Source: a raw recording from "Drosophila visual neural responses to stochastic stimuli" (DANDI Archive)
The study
The authors use two-photon imaging in the optic lobe of living fruit flies viewing visual stimuli. They alter ion channel expression in single cell types of the motion-detection circuit to ask how input timing sets the speed tuning of motion detection.

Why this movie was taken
It is one of many recordings, from manipulated and control flies, collected to measure the responses of individual cell types; it was not chosen for what it shows. A female fly has RNAi against the potassium channel slowpoke in Tm3, an excitatory medulla input to the light-edge motion detector T4. Tm3 axons carry GCaMP6f (930 nm excitation; brighter when calcium rises). Single grey fluorescence panel. The clip covers 0 to 59.69 s in 195 frames, each averaging 4 raw frames (about 0.31 s at the stated 13 Hz; the file's series header says 3 Hz, taken to be an error), so faster changes are blurred. The stimulus and its times are not stored. Scale unknown; orientation may be rotated or mirrored. Frames appear already motion-corrected, so jumps and black margins may remain; 12 raw frames were moved back. Smoothed 1 px, fixed contrast, gamma 0.9, no bleaching correction. Horizontal stripes or uniform flicker are probably stray stimulus light.

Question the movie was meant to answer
How does calcium in Tm3 axons vary over time and place during visual stimulation when slowpoke is targeted, for comparison with control flies?

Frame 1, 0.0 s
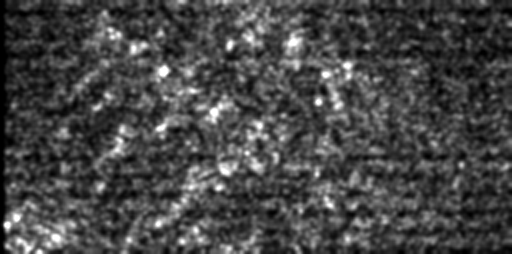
Tm3 neurons repeat across the fly's medulla, carrying signals from the eye's columns to the deep layer where T4 dendrites lie, and onward to the lobula. From other work, light-increase signals reach Tm3 through the lamina neuron L1, and Tm3 and Mi1 make most of the synaptic contacts onto T4 (PMC5435463). The sign is inverted at L1, so Tm3 depolarizes when light increases. Voltage-gated calcium entry in its terminals then drives transmitter release onto T4, which compares this input with neighbouring inputs of different timing to detect moving light edges.

Slowpoke is a potassium channel opened by depolarization and calcium together, so it normally helps repolarize the membrane and limit calcium entry; in other fly neurons its loss broadens action potentials and delays repolarization of motor terminals (PMC3628981). Knocking it down could make Tm3 responses larger or slower, or be offset by other channels; this fly alone cannot say which without controls.

Many Tm3 swellings, probably presynaptic terminals, are already bright across the neuropil, with a few thin oblique processes that are probably axon segments and a dense bright cluster at one corner. That would fit terminals loaded with calcium at the moment the clip opens, but reporter amount alone could make a swelling bright. A single frame, without stimulus timing, cannot separate the two; faint stripes along the scan show that the screen is on.

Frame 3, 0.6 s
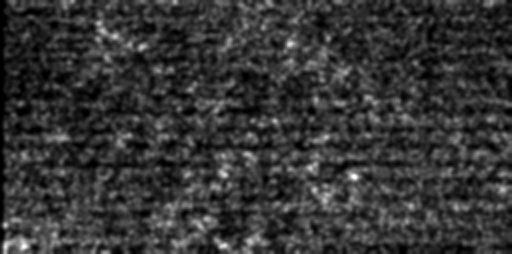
Calcium falls in many Tm3 terminals at once. The scattered swellings lose about half of their brightness above their surroundings between 0.0 and 0.6 s, stepping down in each sample, and most of the corner cluster fades with them. This is what clearance by pumps and buffers would produce after a shared depolarization ends, so the clip probably opened on the tail of a response and those terminals were partly active. Sampling every 0.3 s and the reporter's own kinetics limit how well this fall can show the membrane's repolarization, or any slowing by loss of slowpoke.

A passing movement is the weaker explanation. The tissue does not slip sideways by more than a very small amount, the spots that stand out at 0.6 s lie at sites already visible at 0.0 s, and the central swellings and nearby oblique segments keep their places. A small change in depth cannot be ruled out.

Stripes along the scan continue throughout. At the stated frame rate they recur roughly 180 times a second, probably the projector's own refresh and faster than the fly is likely to see, so the screen may look steady to it.

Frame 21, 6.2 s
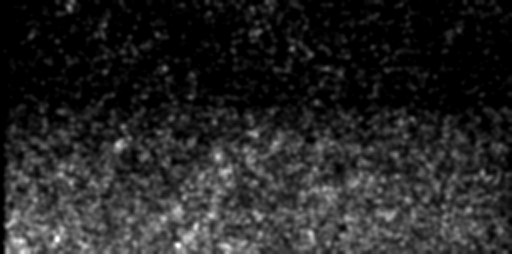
Tm3 terminals settle to a low, even calcium level, then gain calcium together when the light on the screen changes. The shared fall is complete by about 1.2 s, and for the next three seconds or more the swellings hardly vary while the stripes persist. The stripes end between 4.6 and 4.9 s, and by 5.2-5.5 s several swellings and thin processes brighten at sites that were bright at the start, before easing again by 5.8 s. The haze between axons rises too, but an even haze would not sharpen individual swellings. A modest, brief calcium rise is therefore the better reading, probably because screen light has begun to vary.

The darkness at 6.2 s is not Tm3 silencing. It ends at a straight edge, cuts axons and background alike, and leaves about a quarter of the usual signal, as expected if part of the field is missing from three of the four averaged raw frames. Axons there cannot be judged, and the faint puncta say nothing about how much of the haze was reporter signal.

No effect of slowpoke can be read yet.

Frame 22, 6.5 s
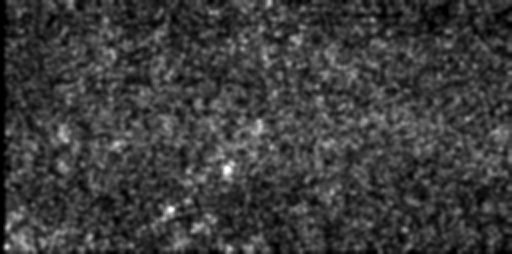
Tm3 axons show no coordinated calcium response in this sample. The shared signal of the responsive swellings stays well below its level at 5.5 s. Tissue that was dark at 6.2 s is visible again because the missing part of the field has returned, so its reappearance is not calcium entry. The haze also weakens in the deeper-lying part of the field, between axons as well as over them, which fits changing stray light.

Two central swellings stand out, the central terminal and one on an oblique axon segment below it. Both sites were already recognizable during the quiet stretch, and their brightness is within the spread they showed then. They are probably terminals with more reporter or steadier resting calcium, seen more clearly as the haze around them dims, rather than columns that have just seen a light increase. Neighbouring swellings and the corner cluster do not brighten with them. Nothing here bears on slowpoke.

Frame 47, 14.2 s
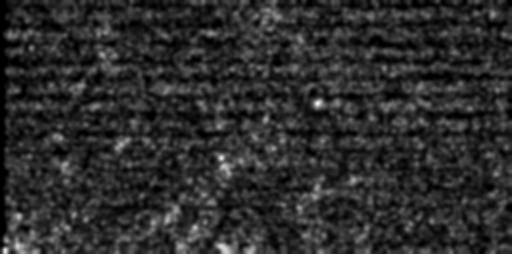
Many Tm3 terminals gain calcium together twice in this interval, each time for about a second or more. The first rise begins at 7.1 s and peaks at 7.4 s, when about four in five of the responsive swellings stand out, then falls by degrees to a much lower level by 8.9 s. The second is strongest at 9.8 s, just as the stripes return, and subsides step by step over about 1.5 s. Both use largely the sites that were bright at 0.0 s, and the central terminal and oblique segments do not dim as the others brighten, so a shared calcium rise explains them better than a change of focus. The tissue does slip sideways briefly at 8.3 s, too late to have made the 7.4 s peak.

From about 11.5 to 14.2 s calcium stays low and even while the stripes continue. The stripes are probably projector refresh over steady light, whereas without them the haze changed from sample to sample. Tm3 therefore probably responds to changes in light, including the change back to a steady screen, and then relaxes. The two swellings noticed at 6.5 s vary without following either rise.

Slowpoke's effect would need the same relaxation measured in controls.

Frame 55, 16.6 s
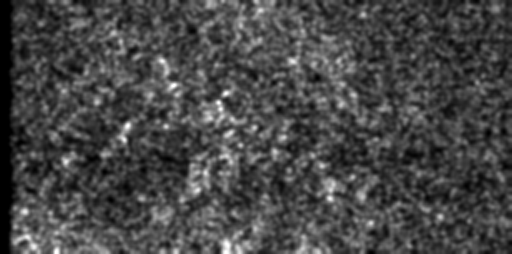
Tm3 terminals stay low in calcium until about 15.7 s and then begin to respond, while the tissue also moves. The stripes are gone by 14.8 s and broader bands of changing light replace them. After a small rise at 16.0 s, several responsive swellings brighten at 16.6 s, at sites used in earlier bursts, as renewed light changes through L1 could produce.

Movement contributes to the 16.6 s sample. The tissue is displaced sideways at 14.8-15.1 s and again at 16.6 s, the oblique processes leading from the central swellings are unusually faint at that moment, and the field's edge has shifted. Calcium entry would not erase neighbouring axons, so this particular loss is better explained by a brief slip, which may include depth.

The rise and the slip overlap, so the size of the calcium change in this one sample is uncertain. Slowpoke's effect cannot be read from it.

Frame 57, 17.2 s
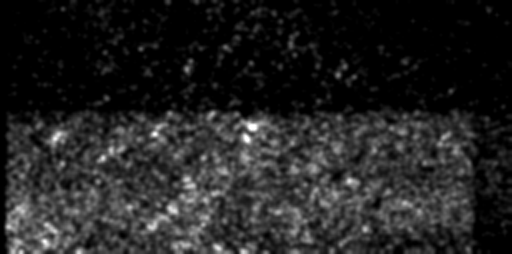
Many Tm3 terminals gain calcium together at 16.9 s. About two-thirds of the responsive swellings are clearly raised, the corner cluster brightens with them, and the spaces between them darken, so added stray light cannot be the cause. The sites match those of the bursts at 7.4 and 9.8 s, the tissue has largely returned to its usual position after the 16.6 s slip, and the central terminal and oblique segments are as bright as usual. A shared, light-driven depolarization through L1 is therefore more likely than a return to focus. Thin winding branches also become distinct, as expected if calcium fills fine neurites as well as terminals.

Its fate in the upper half of the field cannot be followed at 17.2 s. The darkness there is not Tm3 silencing: it crosses axons and background at a straight edge, and a dimmer strip runs along one side, because parts of displaced raw frames are missing. In the part that remains, most branches are dimmer and an outlying swelling and a close central pair stand out. Calcium decay, and slowpoke's effect on it, therefore cannot be measured here.

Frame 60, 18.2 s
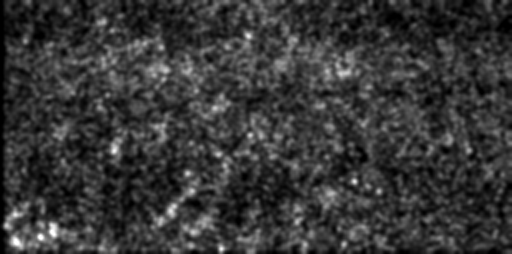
Tm3 terminals stay active together through this interval. The shared signal of the responsive swellings is raised at 17.5 s, peaks at 17.8 s, when more than half of them stand out against dark gaps, and is still well above rest at 18.2 s. The tissue keeps nearly the same position across these samples, and the central terminal and oblique axon segments stay within their usual range, so renewed calcium entry explains the burst better than movement through focus. Stray light varies irregularly at the same time, as it did during the 7.4 s burst, so a changing screen could be driving Tm3 through L1.

The terminals do not all follow the same course. Some swellings bright at 17.8 s are dimmer by 18.2 s, while puncta in the corner cluster stay bright. Different columns seeing different changes could do this, though noise in single samples contributes.

This second rise within a second of 16.9 s overlaps its decay, so no clean fall is available from which to judge slowpoke.

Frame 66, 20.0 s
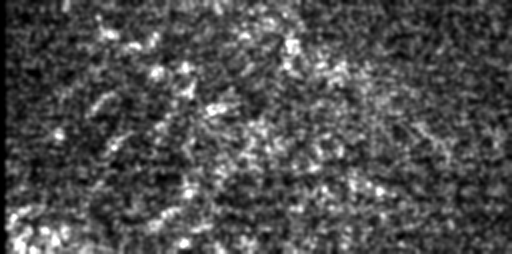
Many Tm3 axons gain calcium together at 20.0 s, the broadest response of the interval. About nine in ten of the responsive swellings, thin oblique branches and the corner cluster brighten within one sample while gaps between them stay darker. The sites match those bright at 0.0, 7.4 and 9.8 s, as expected if known terminals gained calcium.

The light history fits. Activity had eased from 18.2 s to a low at 19.1 s, when the background was also darkest, and recovered partly at 19.4 s. The stripes return at 19.7 s, and the large response follows in the next sample. Return from a dark moment to a brighter, steadier screen would depolarize Tm3 through L1, and stripe onset at 9.8 s brought a similar though smaller rise.

The tissue also shifts slightly between 19.7 and 20.0 s. That may exchange a few fine branches, but the central terminal and oblique segments are not unusual, so a change of focus alone would not brighten so many known terminals. The decay from this peak will be worth following, although slowpoke's effect also needs controls.

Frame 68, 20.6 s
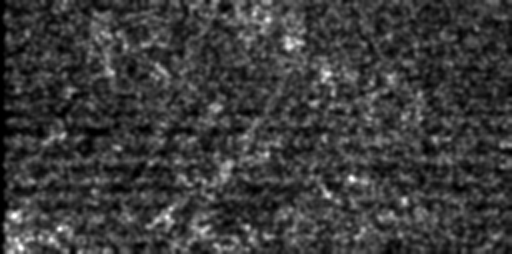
Calcium falls smoothly across the Tm3 terminals after the 20.0 s response. The shared signal of the responsive swellings drops by about a third by 20.3 s and to less than half of its peak by 20.6 s. The tissue holds nearly the same position across all three samples, so the terminals dim largely in place, as calcium clearance after a shared depolarization would predict. The corner cluster falls with them but stays recognizable.

As the responders fade, the central terminal and the oblique segments below it, which had changed little, become the more obvious structures, so a thin process that runs obliquely through the centre at 20.6 s need not have moved into view. A curved branch at 20.3 s that is gone by 20.6 s could still be noise or a small depth change.

Stripes continue, so if they mark steady light, Tm3 is relaxing after the transition, as it did after 9.8 s. The fall takes about half a second, close enough to the sampling interval that it cannot yet be called slow or fast, and slowpoke's effect needs the same measure in controls.

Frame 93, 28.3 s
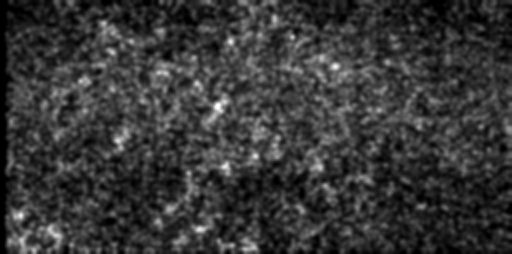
Tm3 terminals finish relaxing, stay low for five seconds, and then become active together again. The shared signal is close to its low level by 20.9 s and varies little until 25.8 s, through the rest of the striped period, which ends at about 24.7 s, and the first dark band after it. A close pair of central swellings stays visible throughout, even in that band, so it is real reporter signal, but it did not follow the earlier bursts either. It probably marks a reporter-rich site whose calcium changes little.

From 26.2 s the responsive swellings rise, with a clear burst at 26.5 s, an easing to 27.7 s and a new rise by 28.3 s. The background light now jumps from sample to sample, as in the earlier stripe-free periods, so changing light probably drives these rises through L1. Their sites recur from earlier bursts and the tissue stays within a small range of positions, making focus drift unnecessary as the main cause.

The beaded oblique segment beside the pair at 27.1 s and an elongated swelling at 28.3 s may reflect different columns, or noise. The rises overlap too much to give a decay from which to judge slowpoke.

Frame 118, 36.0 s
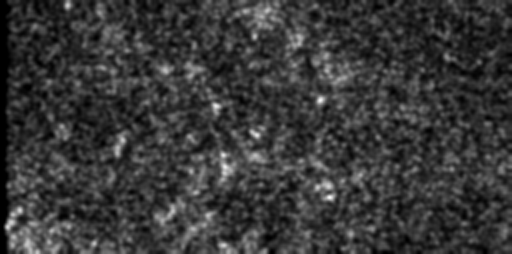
Tm3 terminals respond strongly together, relax when the screen becomes steady, and begin to rise again at the end. At 28.6 s nearly four in five of the responsive swellings are raised, and they remain elevated through 28.9-29.5 s. The stripes return at 29.8 s, with another shared rise that falls to rest by about 31.1 s. Peaks or continuing responses have now accompanied stripe onset at 9.8, 20.0 and 29.8 s, about ten seconds apart, which points to a repeated stimulus period.

From 31.1 to 34.5 s, with the stripes present, shared calcium is low. The central terminal looks brighter at 32.0 and 33.5 s and dimmer at 34.8 s, and it appears as a pair or an elongated patch, but these are irregular changes at a site that has not followed the bursts, so noise or a small focus change is enough to explain them. The oblique segments and corner cluster remain visible in the dark band at 34.8 s, so they are real reporter signal.

With the stripes gone, responsive swellings brighten again at 35.7-36.0 s, near sites bright at 28.3 s. The relaxation after 29.8 s resembles the one after 20.0 s, but slowpoke's effect cannot be judged without controls.

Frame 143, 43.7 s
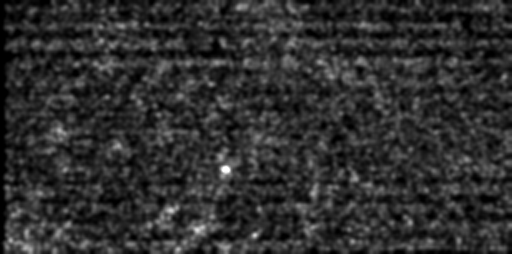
Tm3 terminals hold raised, fluctuating calcium between striped periods, then lose it as the stripes resume. Many responsive swellings brighten at 36.3-36.9 s, ease by 37.5 s and rise again from 37.8 to 38.8 s. An outlying swelling among them is bright at matching sites at 37.2 and 38.5 s and is faint by 40.0 s. The screen light changes irregularly during this activity, so repeated light increases through L1 could produce repeated calcium entry. The stripes reappear at 39.7 s, and the shared signal reaches its low level by 40.0 s without a large onset peak, so the response to that transition varies from cycle to cycle.

The tissue is slightly displaced from 36.3 to 36.9 s and near 39.1 s, which could alter fine branches, but the same responsive sites recur outside those moments.

From 40.0 to 43.7 s shared calcium stays low. The central terminal is faint at 42.5 s and a single bright spot at 43.7 s, but it commonly varies this much in the quiet period while its neighbours do nothing, so noise is enough to explain it. No clean decay here tests slowpoke.

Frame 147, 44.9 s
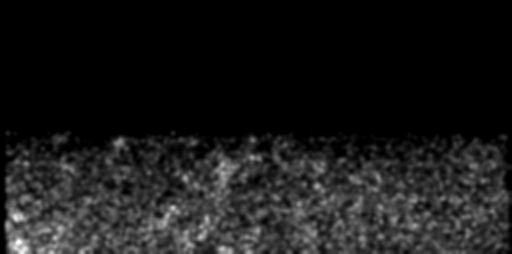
Tm3 terminals remain quiet, with no shared calcium change while the stripes last. The central terminal varies irregularly: bright at 43.7 s and 44.0 s, where it looks like a pair, faint and elongated at 44.3 s, and intermediate at 44.6 s and 44.9 s. Calcium leaving one terminal would dim it steadily in place, and neighbouring responsive swellings do not change with it, so sampling noise, perhaps with a small focus change, explains this better than a response of one column. The two oblique axon segments below it keep nearly the same brightness, although their outline changes from puncta to more continuous processes.

The blackness at 44.9 s is not Tm3 silencing. It removes axons and background completely above a stepped straight edge, because that part of the field is missing from all four displaced raw frames that were averaged. It says nothing about the screen. A swelling near that edge remains, at a site visible since 43.7 s. The stripes, which were still faintly present at 44.6 s, are ending at about this time, as they have roughly every ten seconds. Slowpoke's effect remains unreadable.

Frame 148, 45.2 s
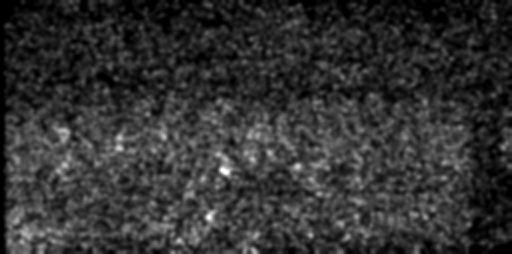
Tm3 terminals show no shared calcium rise at 45.2 s. The central terminal is again a compact bright spot, and a punctum stands out on one of the oblique axon segments below it, but both lie within the range they showed while the population was quiet. The responsive swellings stay near their low level and the corner cluster is no brighter than at rest. Local calcium entry at two sites cannot be excluded, but uneven reporter and the noise of one sample are sufficient.

The part of the field that was black has only partly returned, at about half of the usual signal, and a dim strip runs along one side as at 17.2 s. Both follow if two of the four averaged raw frames were displaced and have parts missing. Weak axons in those parts are therefore not inactive Tm3, and terminals there cannot be compared with the rest. Nothing in this sample bears on slowpoke.

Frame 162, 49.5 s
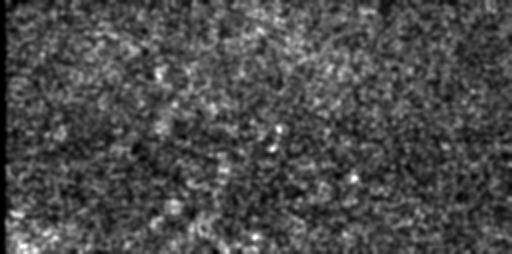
Tm3 terminals gain calcium in several brief bursts, weaker than those of the earlier cycles. After a quiet sample at 45.5 s, responsive swellings rise at 45.8-46.2 s and again at 47.1 s, subside near 48.0 s, and rise moderately at 48.9 and 49.5 s. The stripes are absent and bands of light and dark alternate between samples, so the bursts fall in the same stimulus phase as those around 7, 17, 27 and 37 s. Returning light through L1 is a plausible drive.

At 48.9 s the oblique axon segments and two outlying swellings stand out with some responders. By 49.5 s several are dimmer and a close pair not evident before appears. That exchange could reflect different columns or noise; a small shift in position between 48.6 and 48.9 s may contribute as well.

The central terminal stays within its usual range and does not follow the bursts. Another swelling shines at 48.0 s within the darkened field, so its signal does not come from stray light, but it is lost at 48.9 s. The bursts are too small and too crowded for a decay that could test slowpoke.

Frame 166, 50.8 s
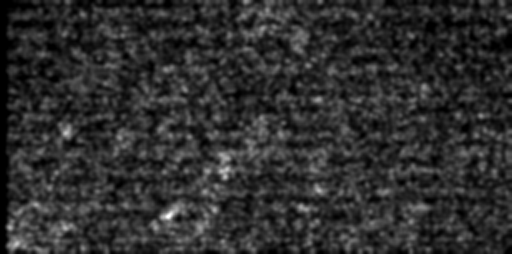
Several Tm3 terminals share a modest calcium rise as the stripes return at 49.8 s, then relax at once. An arc of swellings and the two oblique axon segments stand out while the haze between them falls, so stray light did not add this brightness. About a third of the responsive swellings are clearly raised; by 50.2 s none is, and by 50.8 s the shared signal is at its low level. The position of the tissue hardly changes between 49.5 and 49.8 s, so a sideways slip does not explain it. This onset response, probably through L1, is smaller than those at 9.8, 20.0 and 29.8 s, perhaps because the light just before each transition differs.

The central terminal stays traceable through 50.8 s, and a swelling on one oblique segment is bright at 50.5 and 50.8 s. Neither has followed the shared bursts, so they probably mark reporter-rich sites with steady calcium. With the stripes present, the population again shows no sustained rise, as expected if the screen is steady to the fly. The fall is too small to say anything about slowpoke.

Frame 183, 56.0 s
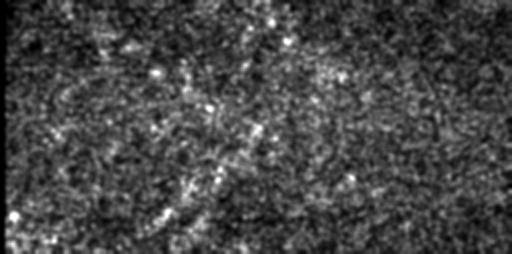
Many Tm3 axons gain calcium together shortly after the stripes end. Shared calcium stays low through the striped period, which lasts until about 54.5 s, and climbs in steps from 55.1 s, so that by 56.0 s about half of the responsive swellings stand out across the neuropil. They lie at known sites, as calcium entry would predict. The haze between them also lifts, but an even haze would not sharpen individual swellings.

The timing repeats that of earlier cycles, with activity returning about half a second to two seconds after the stripes ended near 4.8, 14.7, 24.7, 34.7 and 44.8 s. The stripe-free periods are also when stray light changes from sample to sample, so light increases through L1 are the likely drive. The tissue shifts sideways between 55.1 and 55.7 s and could change fine branches, but it is nearly still from 55.7 to 56.0 s.

During the stripes the central terminal brightens at 52.6 s and is ordinary by 54.2 s, and the swelling on one oblique segment weakens irregularly; neither change is shared. Slowpoke's effect still needs a clean decay and controls.

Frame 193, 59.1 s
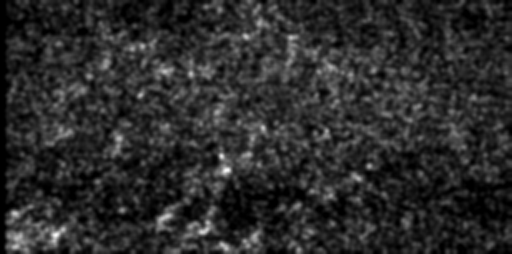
Tm3 terminals keep firing calcium bursts at the same sites through this interval. The shared signal eases at 56.6 s, rises strongly at 56.9-57.2 s, when half to two-thirds of the responsive swellings are raised, falls to a low by 57.8 s, returns at 58.5 s in nearly nine in ten of them, and declines again by 59.1 s. Each burst lasts about half a second to a second. The tissue moves little across the second burst, and the central terminal and oblique segments do not fall as the responders rise, so repeated calcium entry is the better explanation. Brighter stray light accompanies the bursts, suggesting light increases as the drive, although its exact timing is unknown.

Individual branches still differ between bursts: a curved process appears at 57.5 s as an oblique one from 56.9 s is lost. Columns may be driven differently, and noise or a small depth change may add to it. The corner cluster is also raised in these bursts and persists as the haze around it darkens at 59.1 s.

The falls after 57.2 and 58.5 s are steps of calcium clearance, but new rises cut them short. Averaging many such falls in this fly and in controls would be needed to read slowpoke.

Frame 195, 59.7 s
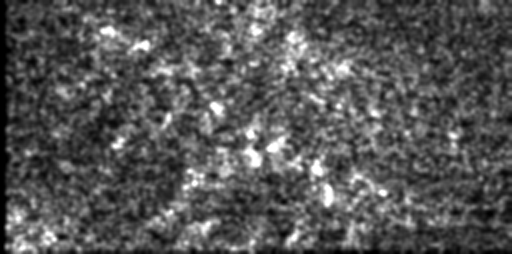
Many Tm3 terminals gain calcium together in this last sample, as the screen changes again. The rise begins at 59.4 s, and at 59.7 s more than four in five of the responsive swellings are raised, many at sites faintly visible at 59.1 s, making it the broadest shared signal of the last seconds. Faint stripes return in the deeper part of the field, about ten seconds after those of 49.8 s. Strong responses near stripe onset also came at 9.8, 20.0 and 29.8 s, with weaker ones at 39.7 and 49.8 s, so the transition probably includes a light increase that depolarizes Tm3 through L1.

The tissue hardly moves sideways between 59.1 and 59.7 s, and the central terminal and oblique segments stay within their usual range, so movement is not needed to explain the rise, although a depth change at some fine branches remains possible. The corner cluster, already raised at 59.1 s, does not brighten further, so terminals are not recruited equally.

The clip ends before any decay, so this response cannot be timed, and slowpoke's effect needs stimulus times and control flies.

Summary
Tm3 carries light-increase signals, inverted by L1, to T4. Depolarization admits calcium at its terminals, and slowpoke normally helps end that depolarization. Here Tm3 calcium follows a ten-second cycle. For about five seconds stripes cross the field (0-4.6, 9.8-14.5, 19.7-24.6, 29.8-34.5, 39.7-44.6, 49.8-54.5 s, and again from 59.7 s); apart from a transient at their start, calcium in the terminals stays low and even. The stripes recur roughly 180 times a second at the stated frame rate, so they are probably projector refresh over a screen that looks steady to the fly. In the five seconds between, stray light jumps from sample to sample and many terminals brighten together in bursts (for example 7.4, 16.9, 17.8, 26.5, 28.6, 36.6, 38.2, 56.9 and 58.5 s). Large shared signals also accompany most returns of the stripes (9.8, 20.0, 29.8 and 59.7 s; weaker at 39.7 and 49.8 s) and relax within about 1.5 s. The tissue slips sideways briefly (8.3, 14.8 and 16.6 s, for example), but that does not account for the bursts, which use the same sites. The black areas at 6.2, 17.2 and 44.9-45.2 s are missing parts of displaced raw frames, not silencing.

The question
Answered for time and place, not for slowpoke. In time, calcium is low under probably steady light, rises in shared bursts under changing light, and falls smoothly after transitions with a time constant of about 0.5-0.7 s (after 0.0, 9.8, 20.0 and 29.8 s), a figure that includes the reporter and the 0.3 s sampling. In place, many swellings rise two- to four-fold above their quiet level in bursts, always at similar sites, and the corner cluster rises with them. The central terminal and the two oblique segments below it hardly change on average. New activity in the stripe-free periods tends to coincide with brighter stray light, which supports a light-driven response, though the far edge used to judge that light may contain some out-of-focus reporter. Two control recordings alternate in the same way between about five quiet and five active seconds. Slowpoke's effect is not answered: that needs stimulus times, averaged responses and many control flies.

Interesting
1. Tm3 responds at the return to probably steady light, then relaxes in about half a second. This may be a light increase out of a dark moment, with the peak varying as the preceding light varies, or recovery from adaptation. I am fairly sure of the transient, less of its cause. Logged stimuli would decide, and comparing this decay with controls would test slowpoke directly.

2. Responsive swellings lie beside steady ones. The steady ones could be reporter-rich axon segments, terminals whose columns look off the screen, or other layers. I am confident of the difference, not its cause. Receptive-field mapping with a layer marker would test it.

3. Within active periods the responsive terminals rise partly together but not identically, whereas during stripes their fluctuations are unrelated, as noise would be. Shared full-field light plus column-specific inputs could do this, though depth changes may add to it. Faster imaging with a calcium-insensitive second fluorophore would separate them.

